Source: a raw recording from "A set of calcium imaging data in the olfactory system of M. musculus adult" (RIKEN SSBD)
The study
In vivo two-photon GCaMP imaging of sensory neurons, their axon terminals in olfactory bulb glomeruli, and mitral/tufted cells, comparing activity during nasal airflow (natural breathing, artificial sniffing or continuous flow) and during odors at several dilutions.

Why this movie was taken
It is one trial of a concentration series that also includes blank, other Hex dilutions and butyric acid. A living, tracheotomized adult mouse is imaged in the olfactory bulb; the signal is GCaMP3 (brighter when calcium rises) in mitral/tufted cells, inferred to be dendrites in glomeruli. The odor is 'Hex' (hexanoic acid or hexanal) 1:100, read from the file label. Artificial sniffing, one cycle per 0.6 s, is inferred. Both panels show the same 509 x 24 µm strip (0.66 µm per displayed pixel). Top: fluorescence in gray. Bottom: dF/F against the mean of 48-53 s; black no change, red +30%, yellow +80%, white +150% or more, blue -25%, cyan -50%. There are 207 frames, 0.106 s apart, each the mean of 3 scans, covering 48.0-69.8 s of a 73 s recording. Stimulus times are not recorded; odor onset near 55 s is inferred from other trials, offset is unknown. The dF/F is blurred; no motion or bleaching correction was made.

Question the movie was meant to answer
Does calcium in this strip change during the odor trial, and if so where, when, in which direction, and with what relation to the sniff cycle?

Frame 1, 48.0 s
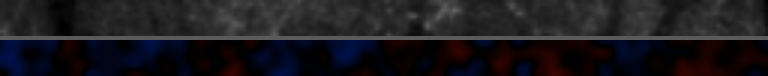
Mitral and tufted cells are the output neurons of the olfactory bulb, and the GCaMP3 signal here probably comes from their dendrites in glomeruli. Each glomerulus collects axons from sensory neurons sharing one odorant receptor. Those axons release glutamate onto the dendritic tufts, and the resulting depolarization and spiking let calcium in. Periglomerular and granule cells inhibit the same output cells, so an odor can lower a glomerulus's calcium as well as raise it. Airflow alone can also drive the pathway, since many sensory neurons respond to mechanical stimulation, so artificial sniffing may impose a 0.6 s rhythm before any odor arrives. The trial asks how Hex at 1:100 changes that activity.

At 48.0 s, well before the inferred onset near 55 s, the strip appears to be at rest. GCaMP3 fluorescence is dim, with a few brighter thread-like or knotted structures, probably dendritic branches, and dark gaps that may be blood vessels or unlabelled tissue. Calcium departs only weakly from baseline, in small scattered patches above and below it, and no glomerulus-sized domain is strongly active. These patches could be sniff-related or spontaneous activity, but one frame cannot separate either from photon noise, which blurring turns into similar blobs.

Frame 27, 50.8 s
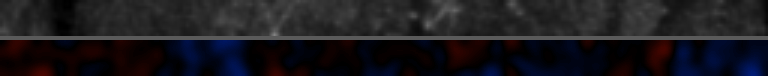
The output-cell dendrites are still in their pre-odor state, but they are not idle: calcium in much of the strip already rises and falls once per sniff. In a domain about 125 µm wide, GCaMP3 fluorescence crests near 48.1, 48.7, 49.3, 49.9 and 50.5 s, every 0.6 s, and dips by up to about 10% between. The largest crests reach about +12%. Dendrites toward both ends pulse in the same rhythm at about half to equal size, so the slight dip across nearly the whole strip at 48.4 s was one shared trough. A separate patch about 40-50 µm wide rises to about +10% at 49.3-49.4 s and fades; it could be part of one glomerulus.

Airflow is the likely driver, since nasal air movement locks sensory neurons to the sniff at least partly through mechanical sensitivity (PMC7378796). A stretch about 100 µm wide within the strip barely pulses at all, which laser fluctuation could not explain, and the dendrites show no sideways movement. Small axial focus shifts cannot be excluded. These pulses set the background that an odor response must exceed or outlast.

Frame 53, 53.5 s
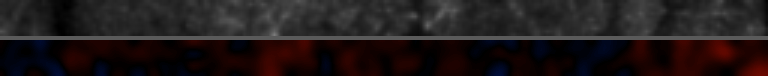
The output-cell dendrites keep pulsing with the sniffs around baseline, with no lasting change before the inferred odor onset near 55 s. In the roughly 125 µm domain, calcium crests near 51.2, 51.7, 52.3, 53.0 and 53.5 s and falls to about -5 to -10% between, again every 0.6 s. The weak rise over about half the strip at 51.7 s and the broad dip at 52.0-52.1 s are successive phases of this one rhythm.

The crests get smaller, from about +4-6% to around zero, so the pulses now sit slightly lower, perhaps because airflow drive drifts. Several neighboring glomeruli probably share this airflow input. The patch that rose near 49.4 s instead wanders more slowly, from about -8% at 52.0 s to +7% at 52.9 s, as expected if output cells of different glomeruli also have their own spontaneous activity. Slight focus movement could add to the shared part, but it would not leave the roughly 100 µm stretch beside it nearly flat.

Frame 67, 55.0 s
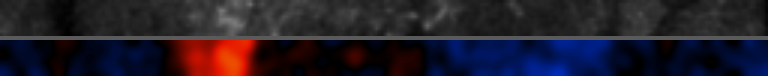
One glomerulus-sized group of output-cell dendrites has abruptly become active, probably the first response to Hex. Between 54.9 and 55.0 s, a single frame interval, GCaMP3 fluorescence rises from baseline to roughly +15-40% across a domain about 50 µm wide, and the knotted dendrites within it brighten in place. Its sharp edge against a quiet neighbor argues against focus movement or laser fluctuation. Sensory axons carrying a Hex-sensitive receptor have probably begun releasing glutamate onto these tufts, depolarizing them and letting calcium in. The timing fits the inferred onset, though a single sniff-driven or spontaneous burst is not yet excluded.

The roughly 125 µm domain lies about 9% below baseline at 55.0 s, but it also dipped to about -10% at 53.8 and 54.5 s and recovered between. These are the ordinary between-sniff troughs of its 0.6 s rhythm, so the low value is not evidence of odor-evoked inhibition.

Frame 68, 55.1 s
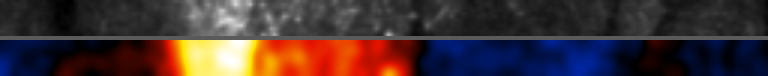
Hex has probably now recruited a second population of output-cell dendrites while the first response grows steeply. In about 0.1 s, GCaMP3 fluorescence in the first domain climbs from roughly +30-60% to +80-150%, as its knotted dendrites brighten in place. The neighboring stretch, about 100 µm wide and near baseline at 55.0 s, rises to about +30-70%, and fine dendrites there brighten too. The step in amplitude between the domains suggests separate glomeruli with different receptors, the second less sensitive to Hex or later to fire. A weaker response could also simply become detectable later. Scattered light from the first domain is unlikely to explain such a broad rise with a sharp far border.

Beyond that border, the roughly 125 µm domain stays slightly below baseline, much as before. It is not being excited, but its earlier dips leave odor-evoked inhibition unproven. This rise far exceeds the pre-odor swings; whether it lasts or repeats with the sniffs is still open.

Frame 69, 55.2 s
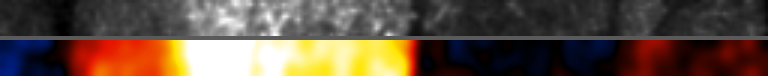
Hex has probably now recruited output-cell dendrites on both sides of the first glomerulus, so the response spans at least three neighboring domains. In about 0.1 s, the first domain passes +150%, where the dF/F display saturates, although its fluorescence suggests it is near +175%. The second climbs to roughly +80-150%, and its fine dendrites brighten in place. This catch-up makes a later start or slower drive a better explanation for its earlier step than weak sensitivity alone. On the other side, a domain about 70 µm wide rises from near baseline to +25-50%. Its plateau ends at a dark gap, probably a vessel or tissue border, which fits a separate glomerulus better than scattered light. The staggered onsets probably reflect differences in receptor affinity or how quickly sensory input accumulates.

The roughly 125 µm domain moves back toward baseline, as its sniff rhythm predicts, so its dip still gives no evidence of odor-evoked inhibition. Dendrites farther along the strip rise to about +10%. A blank trial of the same strip shows a similar rise at this moment, so a change in airflow when the stimulus switches, rather than Hex, probably drives them.

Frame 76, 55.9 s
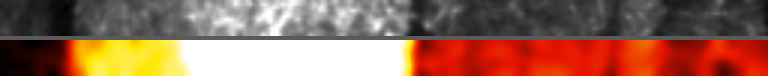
The odor response is persisting and has taken a second upward step, as expected if each sniff delivers another burst of sensory input. In the domain about 70 µm wide, calcium peaks near 55.3 s at about +55%, sags to about +35% by 55.5 s, then climbs to +85-100% by 55.8-55.9 s. The second domain dims slightly and then passes +150%, joining the first. The two steps are about 0.6 s apart, the same as the pre-odor rhythm, so they are very probably sniff-driven. GCaMP3's slow decay probably lets successive bursts add up.

The roughly 125 µm domain rises weakly to about +10% at 55.3 s, returns to baseline at 55.6 s, and reaches about +30% at 55.9 s. That is more than twice its largest pre-odor crest, and in a blank trial its crests stay near +10% around this time, so Hex is probably starting to drive it too, about 0.9 s after the first domain. Odor-evoked inhibition is therefore unlikely here so far. Dendrites beyond it reach about +25-40%, but the far end does about the same in the blank trial, so its rise is better explained by a change in airflow.

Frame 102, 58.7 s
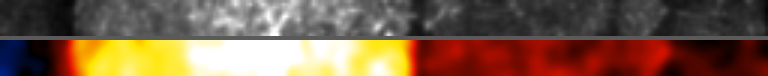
The odor response has settled into a sustained plateau that pulses with every sniff. Output-cell dendrites in the three strongly driven domains stay well above baseline for almost 3 s, and calcium in each crests about every 0.6 s because sensory input is renewed before GCaMP3 fluorescence has decayed. The 70 µm domain swings between about +55-75% and +100-120%. In the first domain, fluorescence beyond the display limit suggests that crests sink from about +200% to +160%, and troughs fall to about +110-115% by 58.5 s. Its drive is already weakening, perhaps through sensory-neuron adaptation or inhibition, while the second domain's crests slip only slightly.

The roughly 125 µm domain is now clearly excited, pulsing between about +10-20% and +35-45%. Its crests come almost 0.2 s after the first domain's, although the two crested nearly together before the odor. Hex has therefore shifted the domains to different phases of the sniff, with the first moving earlier and this one slightly later. A shared focus shift cannot produce that.

Far-end dendrites pulse up to about +20-30%, no more than in a blank trial, so airflow suffices. The dim tissue beyond the 70 µm domain merely continues its small pre-odor pulses, which gives no sign of inhibition.

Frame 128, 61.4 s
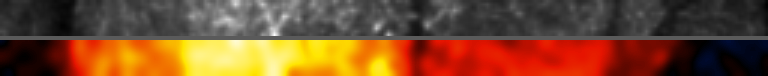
The odor response weakens slowly sniff by sniff and then loses drive abruptly in most of the strip. Through 60.7 s each domain still crests every 0.6 s, with only gentle decline: the second domain from about +185% to +170%, the 70 µm domain from about +115% to +105%, and the roughly 125 µm domain from about +40% to +34%. At the next sniff, near 61.2 s, the second domain reaches only about +95% and the 70 µm domain about +75%. Far-end dendrites, which had been cresting near +20%, barely pass +5%. An abrupt loss shared by separate glomeruli fits the end of odor delivery better than adaptation or inhibition. A blank trial's far-end airflow response also fades at this time, which supports a stimulus switch near 61 s.

The first domain does the opposite at that sniff, cresting at about +145% after +130% the time before, so its input has not yet failed. The roughly 125 µm domain still reaches about +30% at 61.3-61.4 s, slightly later than the others, and has so far lost little. By 61.4 s the second domain is at about +80% and the 70 µm domain at about +55%. Bleaching or a uniform focus shift cannot readily explain such different behavior.

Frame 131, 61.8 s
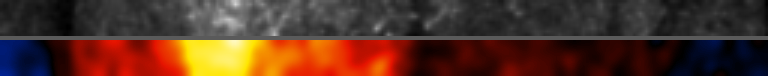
Output-cell calcium falls across all the odor-driven domains as input is withdrawn, and then the first domain alone is driven again. From 61.4 to 61.7 s, GCaMP3 fluorescence drops smoothly in step. By 61.8 s the first domain has climbed back from about +70-75% to almost +100%. Meanwhile the second has sunk to roughly +35-55% and the 70 µm domain to +20-35%. This rise stops sharply at the second domain's border, so focus or laser drift cannot explain it. The first domain also crested earliest in each sniff during the plateau, but its neighbors then followed within about 0.1 s; so far they show no sign of doing so.

The roughly 125 µm domain falls from about +30% to +5-10%, joining the general decline. The fall is fast enough to show that GCaMP3 can follow sniff-scale changes here. Dim tissue at both ends dips slightly below baseline, no further than in its pre-odor pulses, so inhibition need not be invoked.

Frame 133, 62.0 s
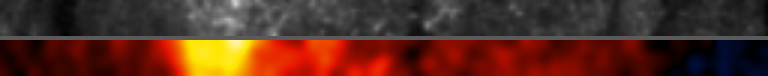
Output-cell dendrites in neighboring glomeruli are now moving in opposite directions, so drive is being set domain by domain. The first domain holds at roughly +80-100% after its rise, but its neighbors have not followed. The second slips to about +30-45%, lower toward its far end, and the 70 µm domain falls from +20-35% to about +10-15%. These two may simply respond later in the sniff, or be losing Hex drive as GCaMP3 fluorescence decays; inhibition spreading from the first glomerulus is possible but untested.

The roughly 125 µm domain instead recovers from +5-10% to about +15-20%, starting about 0.1 s after the first domain's rise. The same sniff may have driven both, and airflow alone could supply such a weak rise. Opposite changes on either side of the dark gap argue against a uniform focus or laser shift. Dim tissue beyond the 70 µm domain returns from below baseline to slightly above it, so sustained inhibition there is unlikely.

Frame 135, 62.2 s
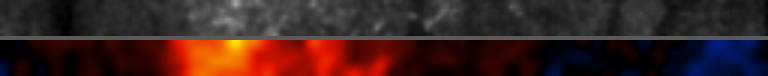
The first domain's latest burst is ending, and its output-cell dendrites are losing calcium again. GCaMP3 fluorescence there falls from roughly +80-85% to about +50% over about 0.2 s. Its successive high points, near 61.2 and 61.9 s, lie about 0.6 s apart, matching the sniff cycle. Each burst probably outlasts its sensory input only briefly before calcium is cleared.

The roughly 125 µm domain drops in parallel from about +15% to near baseline, so its recovery was a brief pulse. The 70 µm domain sinks to about +5%. The second domain slides only from about +28% to +21%, which argues against a uniform focus or laser shift. It shows no delayed rise, weakening the idea that it simply responds later in the sniff. Its smooth slowing tail looks like decay without new bursts, perhaps with weak residual drive.

Far-end dendrites dip to about -7%, about as deep as their lowest pre-odor troughs, so this is probably the between-sniff trough of airflow drive rather than inhibition.

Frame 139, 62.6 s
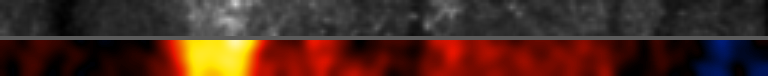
Another burst of input has reached the first domain's output cells, which supports sniff-coupled activity. Calcium there climbs from roughly +50% to about +110-115% by 62.4-62.5 s, then starts to fall. This peak follows the one at 61.9 s by about 0.5-0.6 s, matching the inferred cycle, and is at least as high, so this glomerulus is not simply fading with the others.

The roughly 125 µm domain stays near baseline until 62.3-62.4 s, rises mainly by 62.5 s, and crests at about +15-20% at 62.6 s. It again lags the first domain, by 0.1-0.2 s, probably because its sensory drive arrives later or builds more slowly. This crest is still above its usual pre-odor size and above a blank trial's at this time, so a little Hex drive may remain on top of airflow.

The second domain slips to about +15-20% and the 70 µm domain stays near +5%. Missing a second burst makes lost Hex drive, adaptation or inhibition likelier than a delayed response. Far-end dendrites approach baseline, then dip again, following the airflow rhythm, so sustained inhibition remains unsupported.

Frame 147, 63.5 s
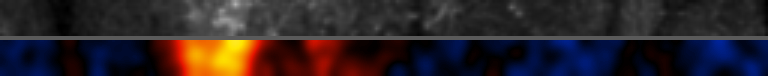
The first domain's output cells receive another burst of input, continuing a nearly cycle-by-cycle rhythm that strongly suggests sniff coupling. Their calcium falls to about +65-80% at 62.7 s, rebounds to roughly +110-140% at 63.0 s, then drops to +55-75% by 63.3-63.5 s. This third successive peak comes about 0.5-0.6 s after the last. Such bursts greatly exceed this domain's pre-odor swings, so airflow alone is an unlikely cause; retained Hex, or its continued delivery, probably still drives the sensory axons.

The roughly 125 µm domain pulses again, but only to about +10-15% at 63.1 s, before slipping to -5 to -10%. Its weaker, slightly later crest could now be mainly airflow-driven. At 62.9 s it is falling while the first domain rises, which argues against uniform focus or laser shifts.

The second domain remains at about +10-25% without a clear burst, consistent with residual drive or slow decay. The 70 µm domain fluctuates around baseline, so its odor response has essentially ended. Shallow dips there and at the far end do not establish inhibition.

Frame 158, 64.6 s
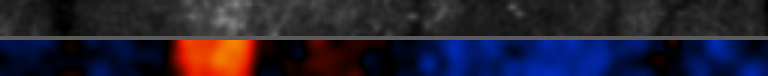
The first domain's output cells complete two more sniff-like bursts, while the other domains have largely stopped following with any odor-sized response. Their calcium climbs from roughly +60% to about +110% at 63.7 s, eases, and peaks again at about +95% at 64.2 s. The run of peaks since 61.9 s now holds a 0.5-0.6 s spacing, so sniff coupling is well supported here. By 64.6 s calcium has fallen to about +40-45%, the deepest trough in this run; the sensory drive may be starting to fail, but the next sniff must show whether the burst returns.

The roughly 125 µm domain pulses to about +5% with the first of these bursts, barely responds to the second, then sinks to about -12%. That is only slightly below its pre-odor troughs, and in a blank trial it sinks just as far after 61.5 s, so neither lateral inhibition nor a rebound after the odor is needed. A slow fall in airflow drive, bleaching or focus drift is more likely. The second domain slips to a few percent above baseline without bursts, as expected if its calcium is simply finishing its decay.

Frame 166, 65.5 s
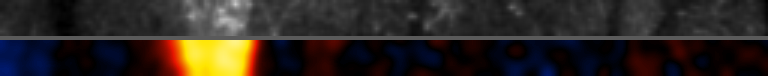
The first domain's output cells are still driven sniff after sniff, so the deep trough at 64.6 s was a pause between bursts, not failing drive. Their calcium climbs from roughly +40-45% to about +90% by 64.8-64.9 s, falls to about +45% at 65.1-65.2 s, then rebounds to about +90-95% by 65.5 s. The 0.6 s repeat matches the inferred cycle. Hex lingering in the nose could sustain this, since the shared fall near 61 s suggests that delivery has ended. The selectivity for one glomerulus may reflect a particularly sensitive receptor or one that releases the odor slowly.

The roughly 125 µm domain keeps a similar, weaker rhythm from a slightly lowered level. It rises from about -12% to -2 to -4% at 64.9-65.0 s, sinks to about -10%, and nears baseline at 65.5 s, lagging the first domain by less than it did during the odor. Airflow probably drives these small pulses, as it did before the odor. The second domain is now at baseline, within a few percent, so its response is essentially over.

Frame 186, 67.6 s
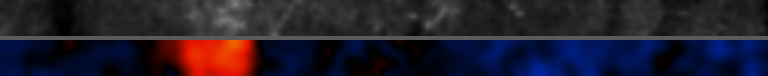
The first domain's output cells are still being driven at every sniff more than 12 s after the odor response began. Calcium crests at about +95% near 66.0 and 66.6 s and at about +80% near 67.3 s, with troughs near 65.8, 66.4 and 67.0 s at about +45-50%. By 67.6 s it has fallen to about +35%. The rhythm stays locked at 0.6 s while the bursts become smaller, as expected if residual Hex is slowly clearing or the sensory axons are adapting. The second domain stays at baseline.

The roughly 125 µm domain goes on pulsing between about -7 to -9% at the troughs and 0 to +4% at the crests, including just above baseline at 67.3-67.4 s. Its troughs match those it had before the odor, so sustained inhibition is not its main influence. At 66.5 s it is still low while the first domain is already climbing, consistent with a short lag. The trough at 67.6 s reaches both ends of the strip, as other between-sniff troughs do, and airflow is the likely shared cause, although slight focus movement could contribute.

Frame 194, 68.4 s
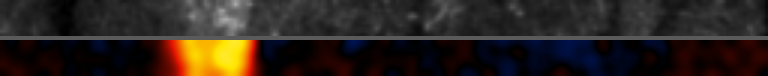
The first domain's output cells complete another sniff-like burst and begin the next, so this glomerulus is still being driven more than 13 s after its response began. Calcium climbs from roughly +35% to +70% by 67.8-67.9 s, falls to about +35% at 68.1-68.2 s, then rebounds to about +75% by 68.4 s as the knotted dendrites brighten in place. Both troughs and high points are about 0.6 s apart, matching the inferred cycle. Lingering Hex acting on sensitive sensory axons could explain this, since neighboring domains lost their drive near 61 s.

The roughly 125 µm domain rises from about -7% to just above baseline at 67.9 s, sinks to about -9% by 68.2 s, and is only partly recovered at 68.4 s. It remains low at 68.3 s while the first domain climbs, which fits a short lag and weak airflow drive better than a uniform focus shift. The second domain stays near baseline without a clear burst.

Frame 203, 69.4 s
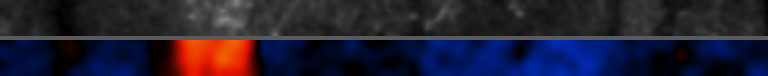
The first domain's output cells finish one sniff-like burst and complete another, so this glomerulus is still being driven more than 14 s after its response began. Calcium falls from roughly +75% at 68.4 s to about +30% at 68.7-68.8 s, recovers to about +75-80% by 69.1 s, then drops to about +35-40% by 69.4 s. Crests and troughs again repeat about every 0.6-0.7 s, close to the sniff cycle.

The roughly 125 µm domain pulses more weakly, cresting slightly below baseline near 68.4-68.5 and 69.1 s and reaching about -10% in the troughs between. Before the odor its troughs were almost as deep, and in a blank trial its late crests and troughs sit at nearly the same levels. The slightly lowered pulses therefore need no Hex-evoked inhibition; reduced airflow drive, bleaching or focus drift could each produce them. The second domain stays near or slightly below baseline. Both ends share the dips, as expected from common airflow input, although slight focus movement remains possible.

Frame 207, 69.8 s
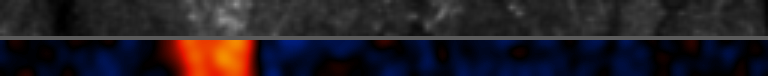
The first domain's output cells fire one more sniff-like burst before the movie ends, so this glomerulus is still driven almost 15 s after its response began. Their calcium climbs from roughly +35-40% to about +70% by 69.6 s, about 0.5-0.6 s after the last crest, then falls to about +45% by 69.8 s as the knotted dendrites dim in place.

The roughly 125 µm domain rises from about -11% to baseline at 69.7 s, about 0.1 s after the first domain's crest, and then slips slightly. Far-end dendrites also reach just above baseline. These are the airflow-sized pulses seen before the odor and in a blank trial. The second domain stays near baseline.

Overall, Hex probably excited three strongly driven domains and, more weakly and later, the roughly 125 µm domain, but only one kept a strong sniff-coupled response. Lingering odor at sensitive receptors is plausible, because the other domains lost their drive together near 61 s. Odor-evoked inhibition is not supported here, since the small late dips also occur without odor.

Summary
Sensory axons sharing one odorant receptor converge on a glomerulus and excite mitral/tufted dendrites, where GCaMP3 reports the calcium entry; local interneurons can oppose this drive. From 48.0 to 54.8 s, calcium in much of the strip pulsed every 0.6 s by about 5-10% around baseline, as expected from airflow. At 55.0 s a domain about 50 µm wide became active. By 55.2 s it passed +150%, and neighbors on both sides had joined it. All three then pulsed with each sniff on a high plateau, the first slowly weakening, and the roughly 125 µm domain rose to +30-45%. Near 61 s drive fell abruptly in the flanking domains, probably because odor delivery ended. The 70 µm domain reached baseline by about 63.5 s and the second by about 65 s. The first kept bursting every 0.6 s, from about +115% down to +70-75% by 69.8 s, probably because odor lingered at sensitive receptors.

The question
Largely yes. Large increases begin at 55.0-55.2 s in three neighboring domains, and a weaker one follows by 55.9 s in the roughly 125 µm domain. Calcium follows the 0.6 s sniff cycle before, during and after the odor, although sniff phase was not recorded. A blank trial of the same strip lacks the three large responses, the sustained rise of the roughly 125 µm domain and the first domain's late bursts, so these are odor-linked. It does show the far-end rise of about +20-30% between 55 and 61 s, which is therefore better explained by airflow. Decreases are weak: the roughly 125 µm domain falls to about -12% at 64.6 s, but it dips almost as far before the odor and as far in the blank. Odor-evoked inhibition is not shown. The offset near 61 s is inferred, and only one blank was compared.

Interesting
1. The first domain outlasts its neighbors by several seconds. It does so about equally in trials labeled 1:300 and 1:2700, so simple dilution of residual Hex does not set its size. A very sensitive, near-saturated receptor is one guess; local circuit activity is another. Measuring odor at the nose and imaging sensory axon terminals at lower dilutions would separate these.

2. Hex shifts the timing of glomeruli within the sniff. The first and the roughly 125 µm domains crest almost together before the odor (lag about 0.03 s), about 0.18 s apart during it, and about 0.06 s apart afterward. The same change appears at 1:300 and 1:2700 but not in the blank, so confidence is fairly high. It could carry odor identity as timing. Recorded airflow and other odors would test this.

3. The three strong responses are similar in size from 1:100 to 1:2700, which suggests saturation, while the roughly 125 µm domain stays weak in all three. Differences in receptor affinity or inhibition that normalizes output could explain this, but the mechanism is a guess. Weaker dilutions and paired imaging of axon terminals would test it.

